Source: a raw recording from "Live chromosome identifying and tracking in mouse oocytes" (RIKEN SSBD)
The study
The authors image single live mouse oocytes in 3D for about 10 h of meiosis I and follow individual chromosomes, to ask how their size and position on the spindle relate to segregation errors.

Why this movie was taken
It is one of nine control-IgG oocytes for an experiment using Trim-Away (antibody-directed degradation) against the cohesin subunit Rec8; the Rec8-depleted oocytes are not in this set. Strain B6D2F1/J; age, IgG dose and treatment time are unknown. Left: maximum projection of 17 confocal planes 1.5 µm apart; magenta, H2B-SNAP (chromosomes); green, tdTomato-CENP-C (kinetochores); overlap whitish; channel identities are inferred from appearance. Right: transmitted light, middle plane, same field. Each panel is 30.4 µm wide (0.059 µm per pixel), only part of the oocyte. 200 frames, 3 min apart according to the archive, 0 to 597 min from the start of recording; no printed clock. The stack was apparently top-hat filtered and registered, so black edges shift; the field appears to follow the chromosomes, hiding their travel through the cell. The spindle is unlabelled and may lie at any angle. Contrast is fixed per channel, planes are lightly smoothed and bleaching is uncorrected.

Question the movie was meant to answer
In a control oocyte, how do the arrangement and position of chromosomes and their kinetochores change over the recording, and when?

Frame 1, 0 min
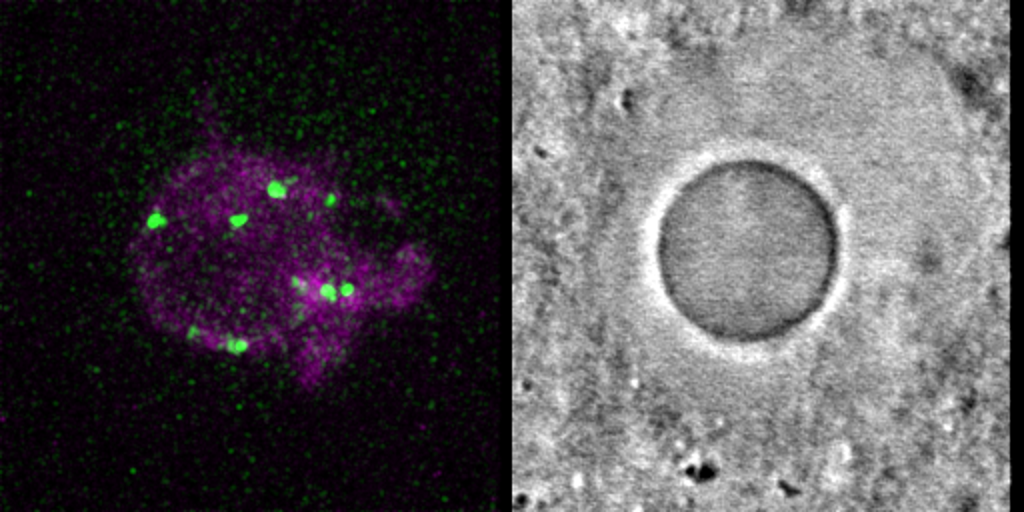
A fully grown mouse oocyte rests in prophase I with 20 bivalents, each a pair of homologous chromosomes linked by crossovers and by Rec8 cohesin along the arms. When arrest lifts, the nuclear envelope (germinal vesicle) breaks down, chromosomes condense, and a spindle without centrosomes assembles around them. Sister kinetochores normally act together, so each bivalent biorients with homologues facing opposite poles. At anaphase I, separase cuts arm Rec8 and homologues part, while protected centromeric Rec8 keeps sisters joined. The study asks how chromosome position relates to errors; this oocyte, with control IgG, should keep its Rec8 and provide the baseline.

The oocyte still appears to be at the germinal vesicle stage. Transmitted light shows an intact nucleolus, about 10–11 µm across, in smooth, granule-free nucleoplasm, although the envelope itself is hard to trace. H2B-SNAP chromatin is diffuse and wraps the nucleolus, with extensions into the nucleoplasm. This resembles the surrounded-nucleolus arrangement, which in other work marks transcriptionally quiet oocytes competent to resume meiosis. CENP-C forms only about eight to ten distinguishable foci, mostly at the nucleolar surface, far fewer than the 40 sister-kinetochore pairs expected, so centromeres are probably clustered in shared pericentromeric heterochromatin. Individual bivalents cannot yet be resolved.

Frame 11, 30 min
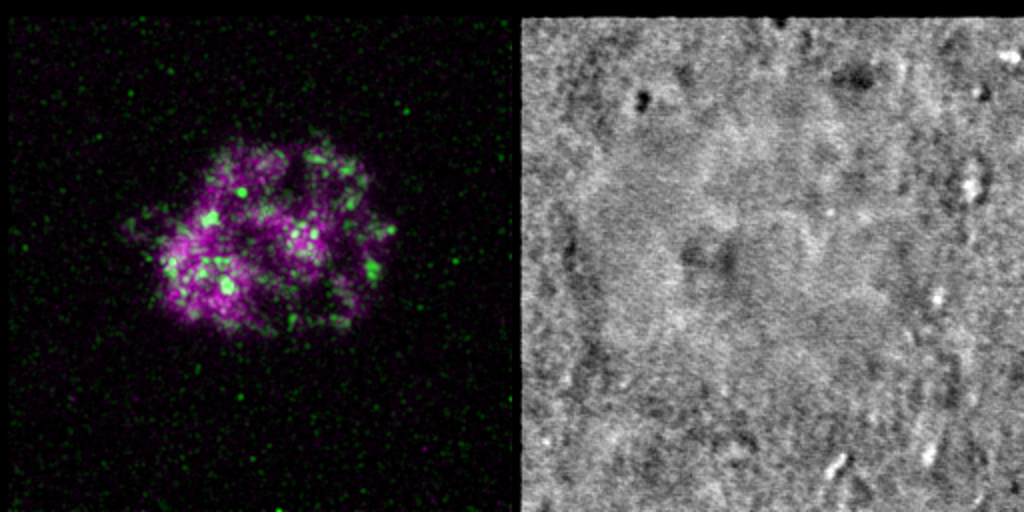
The oocyte has resumed meiosis and broken down its germinal vesicle, probably because rising Cdk1–cyclin B activity phosphorylated lamins, nuclear pores and nucleolar proteins. A smooth nuclear rim, clear at 6 min, becomes uneven by 21–24 min. The faint CENP-C haze filling the nucleoplasm is steady to about 18 min, falls by half between 21 and 24 min and is nearly gone by 27 min, probably as unbound protein leaks through a permeable envelope. Breakdown therefore likely begins at 21–24 min.

The nucleolus shrinks only slightly and becomes irregular until 24 min, then collapses by 30 min to a remnant about 3–4 µm wide, consistent with rapid disassembly.

Chromatin losing this scaffold condenses into brighter, patchy strands and draws in from roughly 20 to 15 µm across between 24 and 30 min. CENP-C now marks many smaller foci, suggesting that clustered centromeres are separating, though weak signal along the chromatin prevents a kinetochore count. Individual bivalents remain unresolved, and no metaphase-like alignment is visible.

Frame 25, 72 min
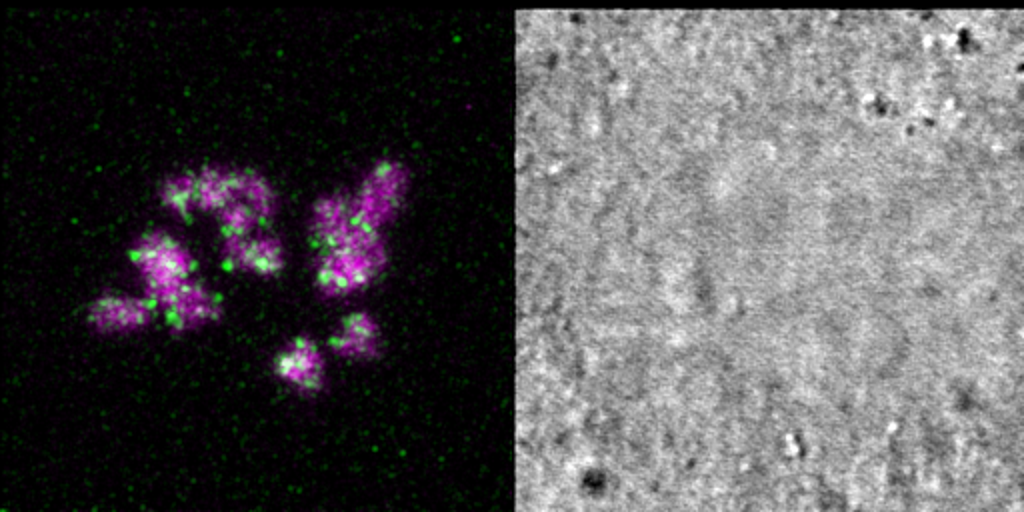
The oocyte is in early prometaphase: it finishes condensing its chromosomes, then spreads them apart. The last nucleolar remnant, faint at 36 min, is gone by 45 min. Meanwhile H2B-SNAP chromatin becomes thicker and smoother; the mass narrows from about 13 to 10.5 µm by 51 min while its long axis stays near 15–16 µm, consistent with continued condensin-driven compaction.

The mass then reverses course. Clefts open by 57 min, and between 66 and 72 min its bridges break, leaving about five or six groups scattered over roughly 21 by 14 µm around a chromosome-poor centre. The smallest, about 3 µm wide, may be single bivalents. In other mouse oocytes, chromosomes move outward over a growing microtubule ball, helped by arm-bound kinesins; that probably happens here too, although the spindle is unlabelled.

CENP-C along the chromatin peaks at about 36–42 min and falls by roughly a third by 48–51 min, leaving distinct foci, many at group edges. Kinetochores still face varied directions, so there is no sign yet of biorientation or a metaphase plate.

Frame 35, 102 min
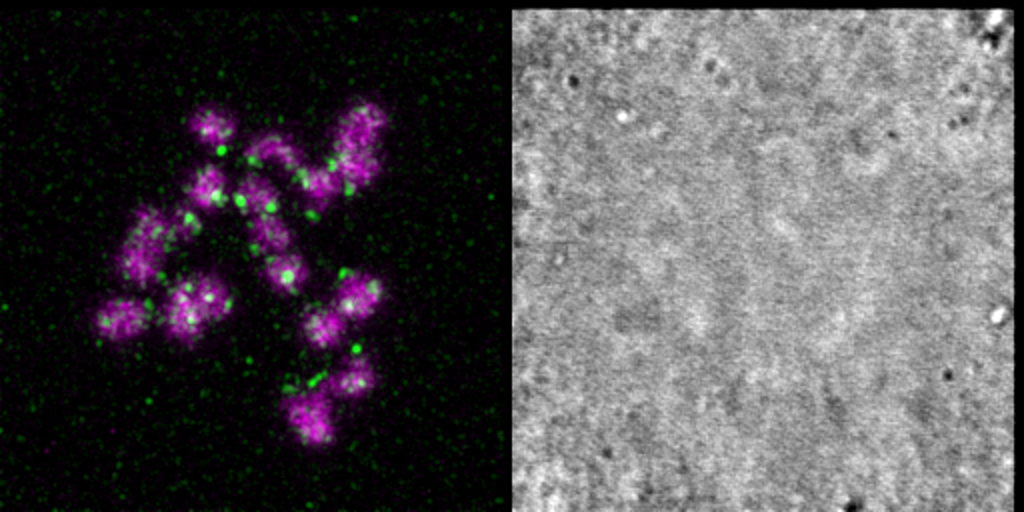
The oocyte continues early prometaphase by individualizing its chromosomes: groups that clung together break into about 15 bodies, approaching the expected 20 bivalents. One large group has split into three by 78 min, and one of these narrows at 87 min and forms two lobes by 93–96 min. Another large group divides between 87 and 93 min. The two small bodies proposed earlier as single bivalents stay undivided throughout, which supports that reading; bigger ones probably still hide two or more in projection.

The territory the set covers grows by about 40% to a maximum near 96 min and then holds at roughly 22 by 18 µm. The gain is mostly along the formerly shorter axis, so the scatter becomes rounder, consistent with continued outward pushing over a growing microtubule mass.

CENP-C foci now project beyond the chromatin, and several outlying bivalents turn them toward the interior. Microtubules probably pull kinetochores inward while arms are pushed outward, as in the prometaphase belt described in other mouse oocytes. However, bodies still cross the middle, so no clear belt, plate or stable biorientation is evident.

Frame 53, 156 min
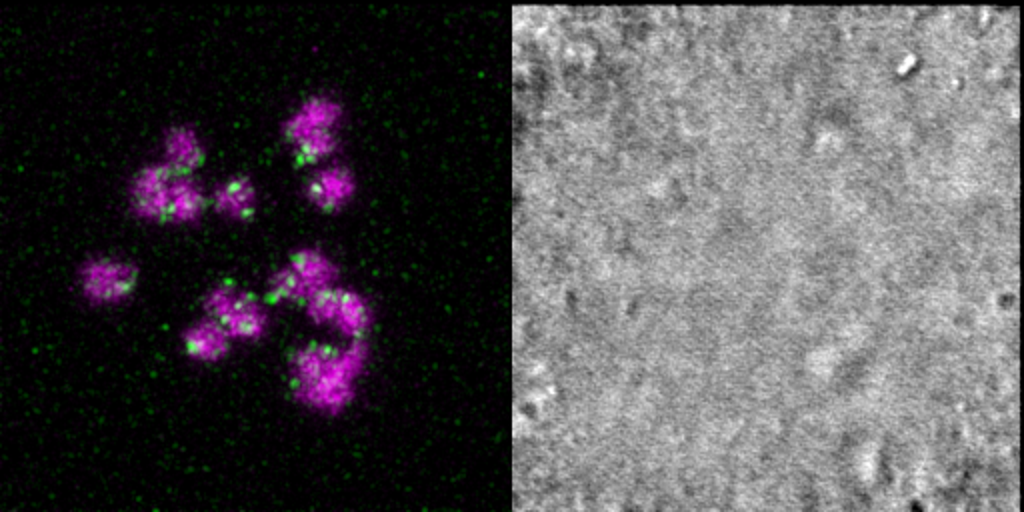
The oocyte remains in prometaphase, but its bivalents now rearrange instead of spreading further. The chain that crossed the middle comes apart: its upper members stay with the upper groups and its lower ones join the neighbouring flank. By 147–156 min most chromosomes sit around a chromosome-poor centre. The territory shrinks only slightly, from about 22 by 18 to 20 by 17 µm, so outward pushing has stopped gaining and is probably near balance with inward pulling over the unlabelled microtubule mass.

About 15 separate bodies become nine or ten, mostly because neighbours crowd together or overlap in projection. Two at the far end close up by 138 min, and at 147 min CENP-C foci line this cluster's inner edge. The isolated outlying bivalent also keeps its brightest focus inward until 138 min, supporting kinetochore pulling with arms held outside.

This looks more belt-like than at 102 min: in other mouse oocytes, chromosomes congress over the spindle surface to the rim of the future equator (PMC12457643). Chromosomes scattered over a ball could project similarly. One small bivalent intermittently shows foci on opposite sides, possibly a biorientation attempt, but the set shares no axis and forms no metaphase plate.

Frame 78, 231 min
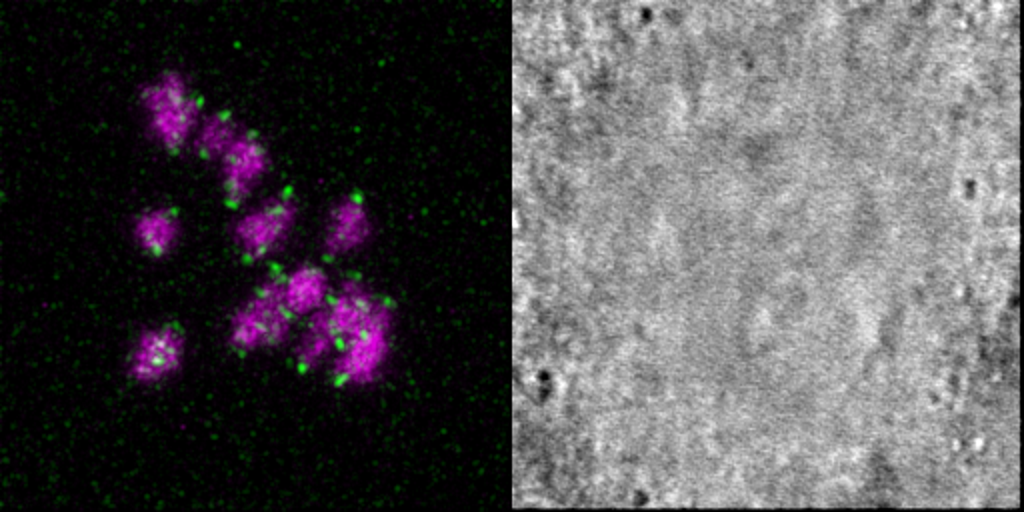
The oocyte is still in prometaphase, but its bivalents are starting to biorient along a shared axis. At 156 min CENP-C foci faced mixed directions. From about 192 min, and more often by 219–231 min, several bivalents carry foci protruding from opposite ends, and some look elongated between them. That fits homologous kinetochores being pulled toward opposite poles while crossovers and arm cohesion resist.

The chromosome-poor centre disappears as the set separates into two groups at 180–192 min, then forms a loose band about 25 µm long by 207 min. At 231 min the clearest bivalents point across this band, as expected if the microtubule ball is becoming a bipolar spindle with its axis across the band; in other mouse oocytes KIF11 sliding does this and stretches the bivalents (PMC12457643). A belt turning from face-on to edge-on could also contribute, since the spindle is unlabelled.

Alignment remains incomplete: bivalents spread off the band again by 219 min, and two still lie well to one side at 231 min, perhaps nearer one pole. There is no compact metaphase plate and no homologue separation.

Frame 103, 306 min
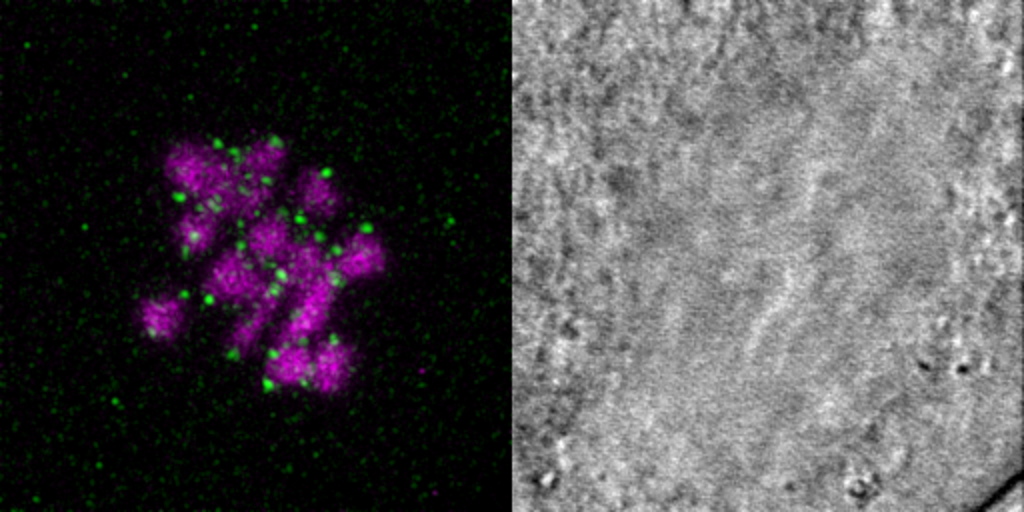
The oocyte is bringing its bivalents onto a common spindle axis, strengthening the biorientation seen at 231 min. By 270–282 min many lie roughly parallel, stretched into rods with CENP-C at opposite ends, as expected when opposed kinetochore pulling meets crossovers and intact arm cohesion. Faint parallel streaks in transmitted light largely follow the bivalents themselves, so they confirm the rods' orientation but are not independent evidence of spindle fibres.

Congression is also reversible. One bivalent leaves the group's margin at 249–252 min and travels along the rods' axis until a gap of about 8 µm separates it at 258 min. It stays some 6–7 µm away until 276 min, then returns steadily and rejoins by 294 min. Losing attachment to one pole and being drawn toward the other, then recovering, would produce this. Another bivalent remains 1–3 µm off on the opposite side, probably toward the other pole, despite often showing foci at both ends. At 306 min the band is about 18 µm long, but some bivalents look rounder, perhaps tilted. There is no tight plate or homologue separation.

The oocyte's edge enters the field by 294–306 min; because the field follows the chromosomes, they are probably nearing the cortex, though oocyte rotation or focal change could contribute.

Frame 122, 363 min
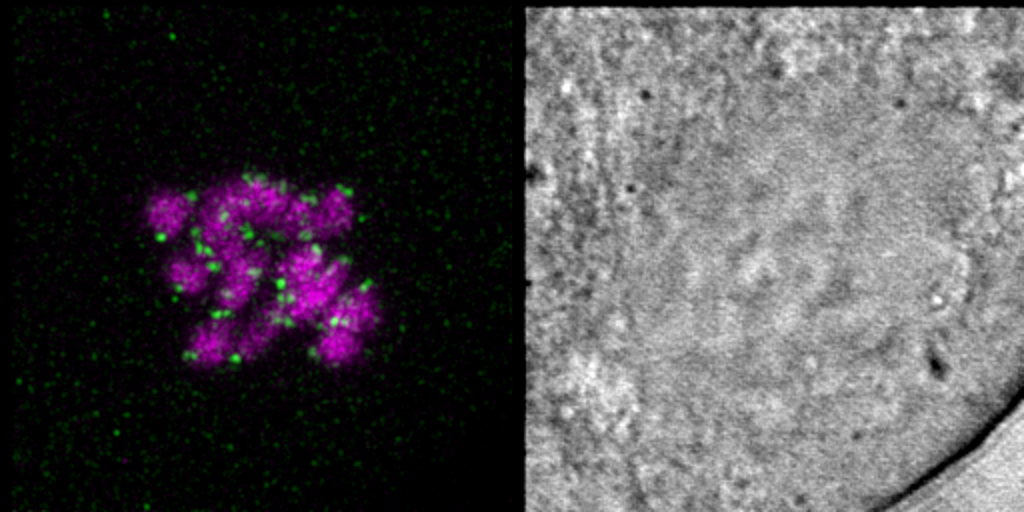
The oocyte is still congressing its bivalents in late prometaphase, and the persistent straggler now joins the others. It stays separated by a gap of about 1–2 µm through 345 min, closes it by 348–351 min and sits at the group's margin through 363 min. Its journey is probably driven by kinetochore pulling from the opposite pole plus chromokinesin pushing on its arms.

Tension is clearest at 354 min, when several bivalents form parallel rods with CENP-C near their ends. By 360–363 min the set is more compact, about 16 by 12 µm, covering roughly a fifth less area than at 306 min, but fewer rods share an axis. That last change, within 9 min, may be spindle tilting as much as tighter alignment. There is no distinct plate or homologue separation.

The group's centre comes from roughly 19 to 15 µm from the oocyte edge. Actin-driven migration is plausible, though oocyte rotation or focal change remains possible. The rods lie roughly parallel to this edge, so no pole clearly leads toward it.

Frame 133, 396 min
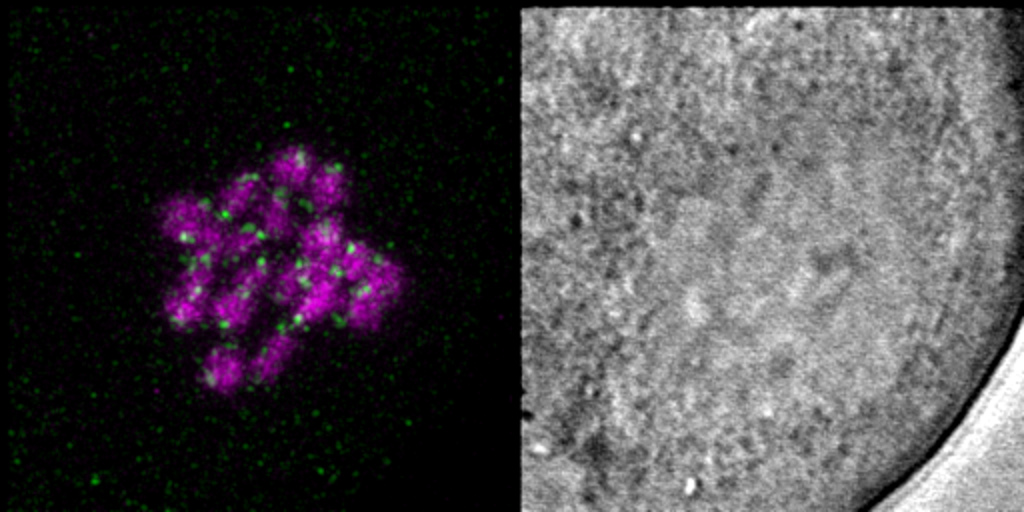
The oocyte is still in late prometaphase: its bivalents hold or regain tension along a shared axis but do not form a tight plate. At 384–390 min many are short parallel rods with CENP-C toward opposite ends, as expected when homologous kinetochores pull against chiasmata and intact arm cohesion. The compaction seen at 363 min does not last. The set spreads by about a fifth in area by 381 min, and at 396 min it is still roughly 16 by 13 µm and loosely arranged, so either congression is still incomplete or a plate is tilted toward the viewer; both could apply.

One marginal bivalent shuttles along the rods' axis. It is 1–1.5 µm clear of the group at 369–372 min, touches it at 375 min, moves out again to nearly 2 µm by 378–384 min with its brightest focus facing away, and is back beside another rod by 393–396 min. Such back-and-forth suggests unstable attachments and temporarily unequal pulling from the two poles.

The group's centre comes slightly nearer the oocyte edge, from about 15 to 14 µm, consistent with slow continued migration. The rods remain roughly parallel to the nearest edge, and no homologues separate.

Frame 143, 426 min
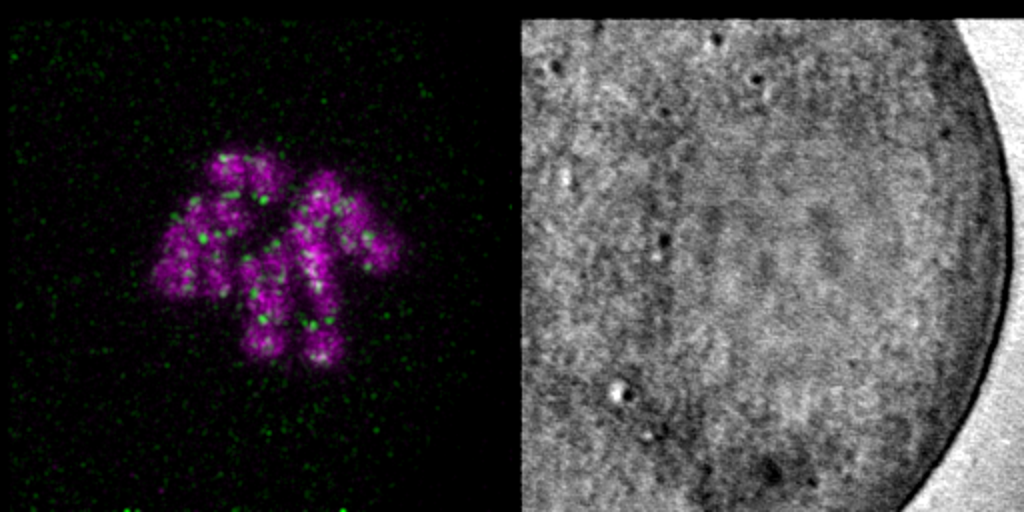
The oocyte remains in late prometaphase, and its bivalents now turn as a unit. Between 396 and 426 min, bodies at one end of the set shift one way while those at the opposite end shift the other, amounting to about 35–40°, with neighbours largely kept. The direction of the nearest oocyte edge turns in the same sense by nearly 30°, and the rods still lie roughly parallel to it. This suggests that the whole oocyte mostly rotated; a spindle turning on its own is less likely to explain more than a small part.

Within the turning set, alignment still shifts slightly. One bivalent stands clear at 405 min and is back by 408 min, when a pair at the opposite end separates; that pair rejoins by 414 min. These gaps are all under 1 µm, much smaller than earlier excursions, and unequal pulling on opposed kinetochores probably drives them. Many rods keep CENP-C near both ends, so tension persists.

The set, about 15 by 12–13 µm, forms no tight plate, and no homologues separate; checkpoint signalling may still restrain anaphase. Its centre stays about 13–14 µm from the edge, so migration has nearly stopped.

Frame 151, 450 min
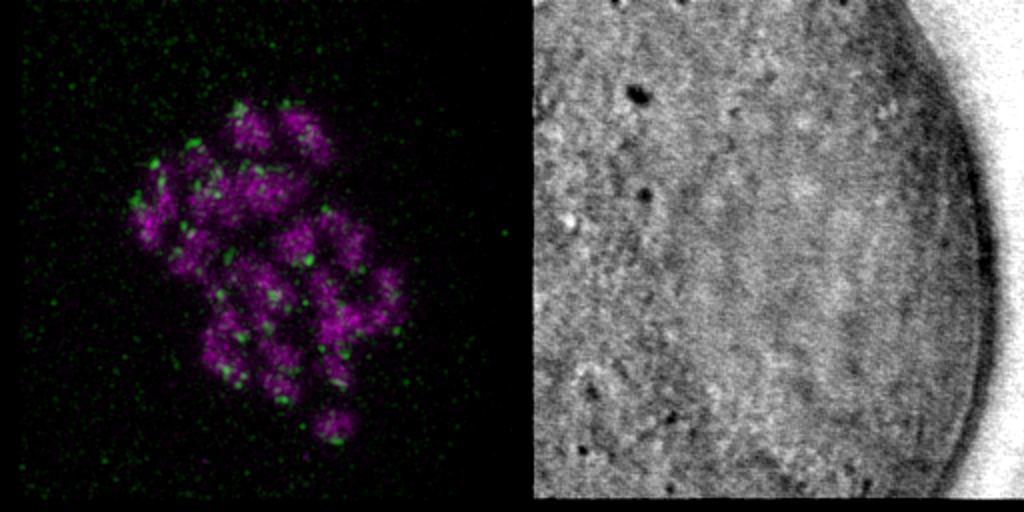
The oocyte has very probably begun anaphase I, and abruptly. At 447 min the bivalents are drawn together, about 14 µm across, closing the gaps between 426 and 441 min. By 450 min they have become smaller, dimmer bodies spread over about 21 µm and divided by an oblique cleft. CENP-C lies on the outward side of many bodies in each set, as expected when kinetochores lead homologues poleward. Tilting alone would hardly make the bodies smaller. Separase has probably cut arm Rec8, releasing chiasmata, after APC/C activation destroyed securin and cyclin B.

The two sets look unequal, with several bodies still near the cleft, but overlap prevents a count. One body leads alone toward the far pole, next to where a bivalent sat apart earlier; missegregation cannot be judged yet.

No tight plate appeared beforehand, so some of the loose "late prometaphase" arrangement may have been metaphase viewed obliquely. The sets part roughly parallel to the nearest oocyte edge, about 12 µm away, and no cleavage furrow is visible.

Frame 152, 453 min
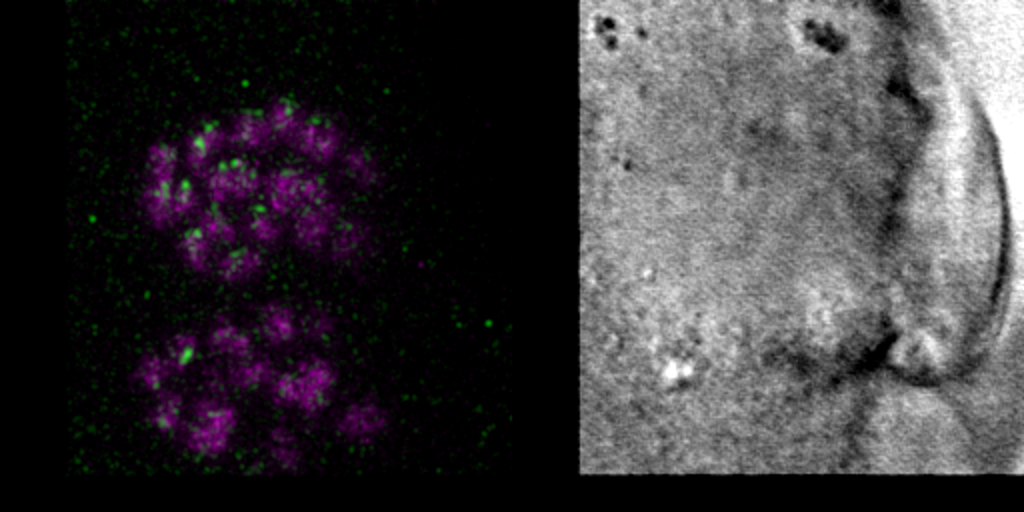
The oocyte is now clearly in anaphase I: the homologues have parted into two sets with a chromosome-free gap of about 1.5–2 µm. The set centres move from roughly 8–9 to 11–12 µm apart, about 1 µm/min in projection, as expected when kinetochore fibres shorten and the spindle elongates. The line joining them also turns by nearly 30°, so the spindle is already reorienting. The bodies near the cleft have joined one set or the other, and no laggard is visible. CENP-C still leads along the outer side of one set; the other is dimmer and lies close to the field's limit, so 20:20 segregation cannot be checked.

The cortex beside the separating sets also deforms abruptly. A clear crescent, about 6–7 µm deep, now lies outside a ragged dark line and ends at a sharp notch near the gap. This is probably actomyosin-driven blebbing or an early one-sided furrow leading to polar body extrusion, although a focus or position jump could exaggerate it. An early one-sided furrow would fit other mouse oocytes, in which spindles near the cortex but not perpendicular to it furrow about 10 min sooner than usual, and only on the near side (PMC6168559). No polar body is closed off.

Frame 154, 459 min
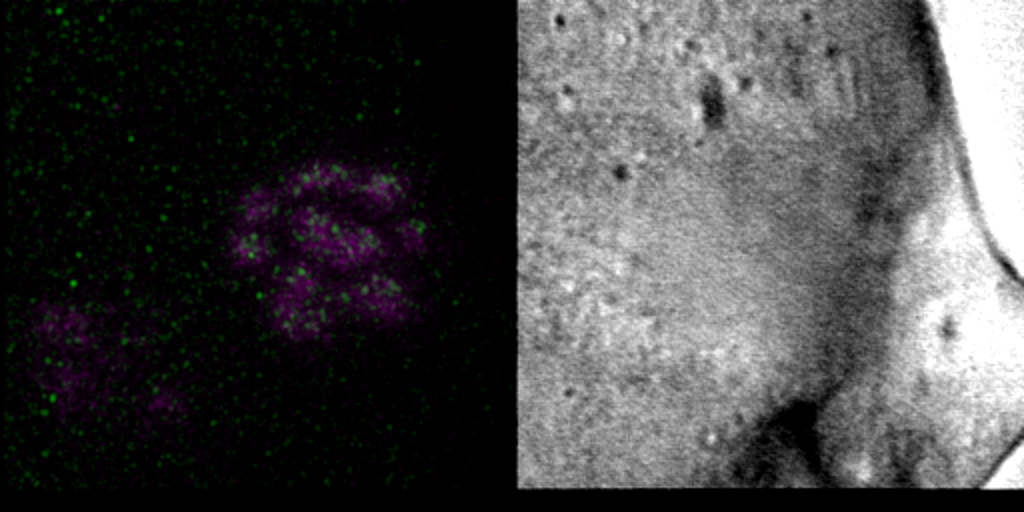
The oocyte is swinging its anaphase spindle toward the cortex, apparently to place one homologue set in the first polar body. The line joining the sets ran roughly parallel to the nearest edge at 453 min; by 459 min it has turned by about 60–65° in projection. The local edge tilts much less, so whole-oocyte rotation is an unlikely explanation. In other mouse oocytes, actin polymerizing after anaphase I onset drives the spindle into the cortex (PMC6168559); the rotation itself is best explained for meiosis II, by furrow ingression plus attraction of chromosomes to the polarized cortex (PMC8448345). Similar forces may act here.

The leading set moves from about 8 to 2–3 µm from the dark inner boundary of the bulge and becomes more compact. The centres are now roughly 15–16 µm apart, consistent with continuing anaphase B. The other set fades sharply at 456 min, probably tilting out of the imaged depth. The leading set dims more gradually, so chromosome counting and CENP-C orientation remain unreliable.

The bulge persists and grows beyond the field, while its notch becomes a dark wedge. This favours polar-body protrusion with one-sided furrowing over a position jump. The leading set is at its base; no polar body is closed off.

